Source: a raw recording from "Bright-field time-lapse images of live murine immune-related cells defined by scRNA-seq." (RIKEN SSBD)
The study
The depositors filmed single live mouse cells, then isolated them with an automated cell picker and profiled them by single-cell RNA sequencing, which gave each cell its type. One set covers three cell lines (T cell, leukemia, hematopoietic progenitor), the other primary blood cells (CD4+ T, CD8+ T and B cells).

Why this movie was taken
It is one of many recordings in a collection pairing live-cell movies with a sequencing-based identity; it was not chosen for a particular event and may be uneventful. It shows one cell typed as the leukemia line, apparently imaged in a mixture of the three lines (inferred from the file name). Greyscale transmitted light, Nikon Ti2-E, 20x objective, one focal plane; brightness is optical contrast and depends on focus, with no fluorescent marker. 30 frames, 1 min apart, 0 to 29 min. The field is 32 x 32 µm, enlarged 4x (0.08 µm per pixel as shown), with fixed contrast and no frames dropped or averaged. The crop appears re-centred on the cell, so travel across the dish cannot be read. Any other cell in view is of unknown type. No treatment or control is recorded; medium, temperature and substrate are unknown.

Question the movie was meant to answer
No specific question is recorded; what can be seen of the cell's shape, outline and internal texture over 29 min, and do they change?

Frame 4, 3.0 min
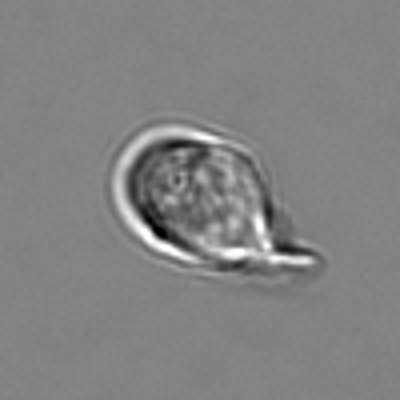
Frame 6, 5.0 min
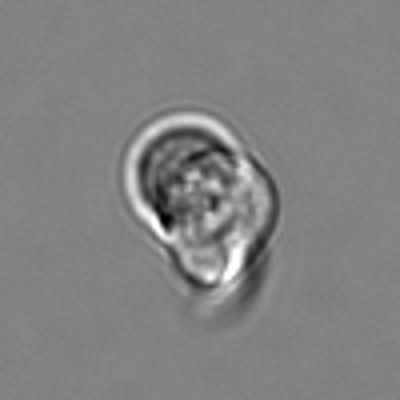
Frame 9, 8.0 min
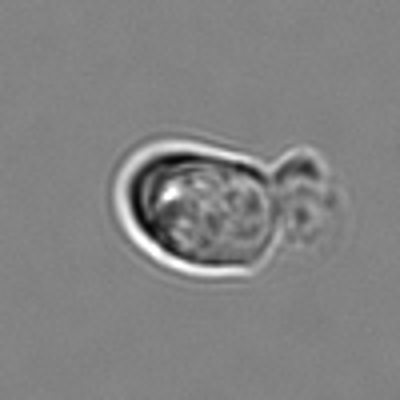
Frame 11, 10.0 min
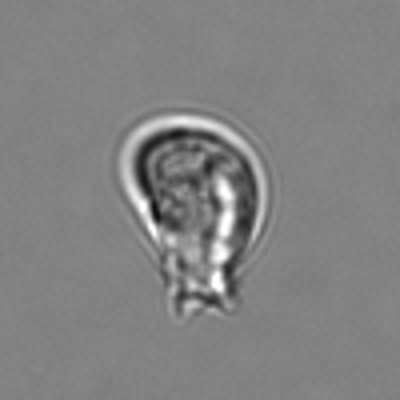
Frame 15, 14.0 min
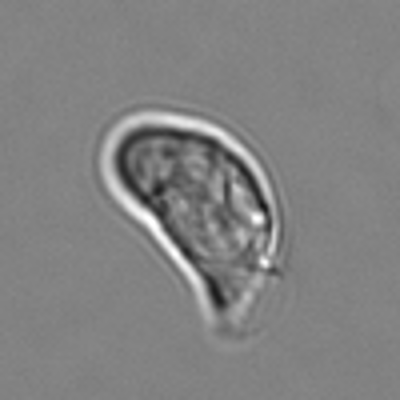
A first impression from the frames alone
The stationary cell's ruffling site flips between two flanks almost every minute. Seen: at 4, 6 and 8 min the thin veil sits on one flank, with the one-sided notch beside it at 4 and 6 min and at the veil's base at 8 min. At 5, 7 and 9 min the protrusion lies on the other flank, roughly a quarter turn away. From 10 min the pattern loosens: second flank at 10, both at 11, first flank and along the edge at 12, between the two at 13, second flank at 14. The dome stays in place meanwhile. The notes treat these as separate ruffles and mention only one swing, at 9-10 min. Inference: two competing actin sites may inhibit each other in turn, or one ruffle wave may circulate round the free margin and be sampled about twice per lap. Known: alternating left-right pseudopods and rotating actin waves occur in other amoeboid cells. Five flips in a row is suggestive, but sampling once a minute can alias a faster motion.

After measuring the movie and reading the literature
Ruffles swap sides five times, perhaps by chance
In one mouse leukemia cell the thin ruffle appeared on alternate sides in six successive one-a-minute images (five swaps), but a run that short is not distinguishable from random order, and side-to-side protrusion is already known in amoeboid cells.

The test that a rhythm needs came out negative or underpowered, so that comes first. With bearings shuffled and gaps respected, an alternating run of six frames appears in 18% of orders for 3-14 min and 32% for the whole movie, and neither lag correlation nor flip frequency departs significantly from chance. Simulated strict alternation would have been found in essentially every trial over 12 or 28 frames, so strict movie-long turn-taking is contradicted. A weaker bias, such as the three-to-one preference known in Dictyostelium, would often be missed, and six frames alone cannot test anything. Two readings lean the other way: automated bearings, and the other of two sites at 12 min, bring p to 0.067-0.10 for 3-14 min. None passes 0.05, and the window was chosen after the run had been seen.

What is seen is real. This cell has a smooth dome at upper left and thin ruffles on the opposite side. Between 4 and 9 min the ruffle changes flank in 5 of 5 successive intervals. Automated bearings run -7, -90, +20, -84, +7, -95 deg, and scoring in shuffled, rotated frames agrees within about 28 deg. The positions are about 100 deg apart, or 75 deg measured from the dome. Re-centring cannot rotate or mirror a frame, and no averaging is recorded, so processing did not create the swaps. It does hide travel, so 'stationary' is unsupported. Sampling once a minute could alias faster motion.

In other cells, 0 of 2 scored leukemia movies alternate; successive positions tend, if anything, to resemble each other. A third leukemia cell holds its late protrusion mostly at one corner. The T-cell and progenitor movies gave nothing to score.

I favour, at about 60%, one broad front that makes brief ruffles in no fixed order. Two remembered sites (18%), a travelling ruffle wave (11%) and body rocking (10%) remain. Rocking could not be tested: interior registration was ambiguous. There is no actin marker, so competition and inhibition are untested.

The nearest paper opened describes odd and even pseudopods from two remembered front sites, a scheme proposed to extend to neutrophils. Side-switching strongest near 90 deg, three-to-one alternation, waves on loosely alternating sides and thin sheets in HL-60 cells are also in print. Only the cell type and minute spacing would be new, in one cell. The record is silent, and I found no paper for the dataset. Imaging many such cells every 2-5 s would settle it.

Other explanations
1. Alternating ruffles from two front sites with short-term memory, as a brief episode or weak bias. For: two bearings about 100 deg apart; the near-significant readings above. Against: not above chance, 0 of 2 scored cells repeat it, lost after 9-14 min; Dictyostelium pseudopods last seconds to tens of seconds, so minute frames would skip several. About 18%.
2. A ruffle wave circulating or sweeping the free edge, aliased by sampling. For: edge-wide bright seams at 9, 11 and 12 min; protrusion waves known in Dictyostelium (PMC3305346). Against: no frame pair resolves travel. Needs 2-5 s imaging, not available. About 11%.
3. Whole-body rocking or twisting that carries one protrusion. For: the scored rear axis also shifts between the two sets (about 156 against 129 deg), and the half-halo suggests tilt. Against: the protrusion still moves about 75 deg relative to the dome. The direct test, interior registration, failed to decide: correlations 0.33-0.61 with rival angles nearly as good, though a planted 30-deg rotation was recovered at 0.995. About 10%.
4. Display or excerpting artefact. No averaging, projection or dropped frames are recorded. Re-centring can shift but not rotate or mirror the image; the dome stays upper left and background is constant. It cannot create the swaps, but it hides travel, and one focal plane hides out-of-plane twist. Minute sampling could create an apparent alternation from faster motion (rival 2). As pure artefact, below 1%.

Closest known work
Nearest: PMC7465517 (opened, passages): review; position memory gives odd-numbered pseudopods at one site and even-numbered at another, in the front 30% of polarised cells; proposes the model is largely conserved in neutrophils and mesenchymal stem cells. Same: two front sites in turn. Differs: mainly Dictyostelium, resolved in time, many pseudopods. Left as new: only the cell type and the minute spacing, in one cell and not above chance.
PMC2668753 (opened, passages): split pseudopods about 55-60 deg apart alternate about 3 times more often than they repeat a side. Differs: smaller angle, Dictyostelium, about 2000 pseudopods.
PMC3310873 (opened, passages): excitable cortex with memory; zig-zag ratio highest when the child emerges about 90 deg from its parent. Same: near-quarter-turn geometry. Differs: model plus Dictyostelium, seconds scale.
PMC3305346 (opened, passages): protrusion/curvature waves on loosely alternating sides, about 35 um/min without surface contact. Same: the wave alternative. Differs: Dictyostelium, fast imaging.
PMC5614560 (opened, passages): HL-60 cells make free-standing thin sheets and rosettes. Same: veil morphology. Differs: passages read did not report side-to-side alternation.
PMC10553818 and PMC10150694 (not opened, search abstracts only): local negative feedback of Rac and competing fronts in HL-60 cells; leads on mechanism only.

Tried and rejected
Automated bearings failed in frames with a rear fibre (e.g. 16, 17, 23, 28 and 29 min point at or near the fibre) and in the two smoother sister cells, so whole-movie and sister-cell tests use hand scores. The first shuffle test joined non-adjacent frames across gaps; it was repeated with gaps respected, same conclusion. I first assumed that scoring the lower 12-min site would weaken alternation; tested, it raised the flip fraction from 0.64 to 0.82 (p 0.067) at 3-14 min, while whole-movie values barely changed. Halo direction as a dome axis was noisy in the sister cells and was not used. Interior rotation registration was ambiguous despite a working planted control.

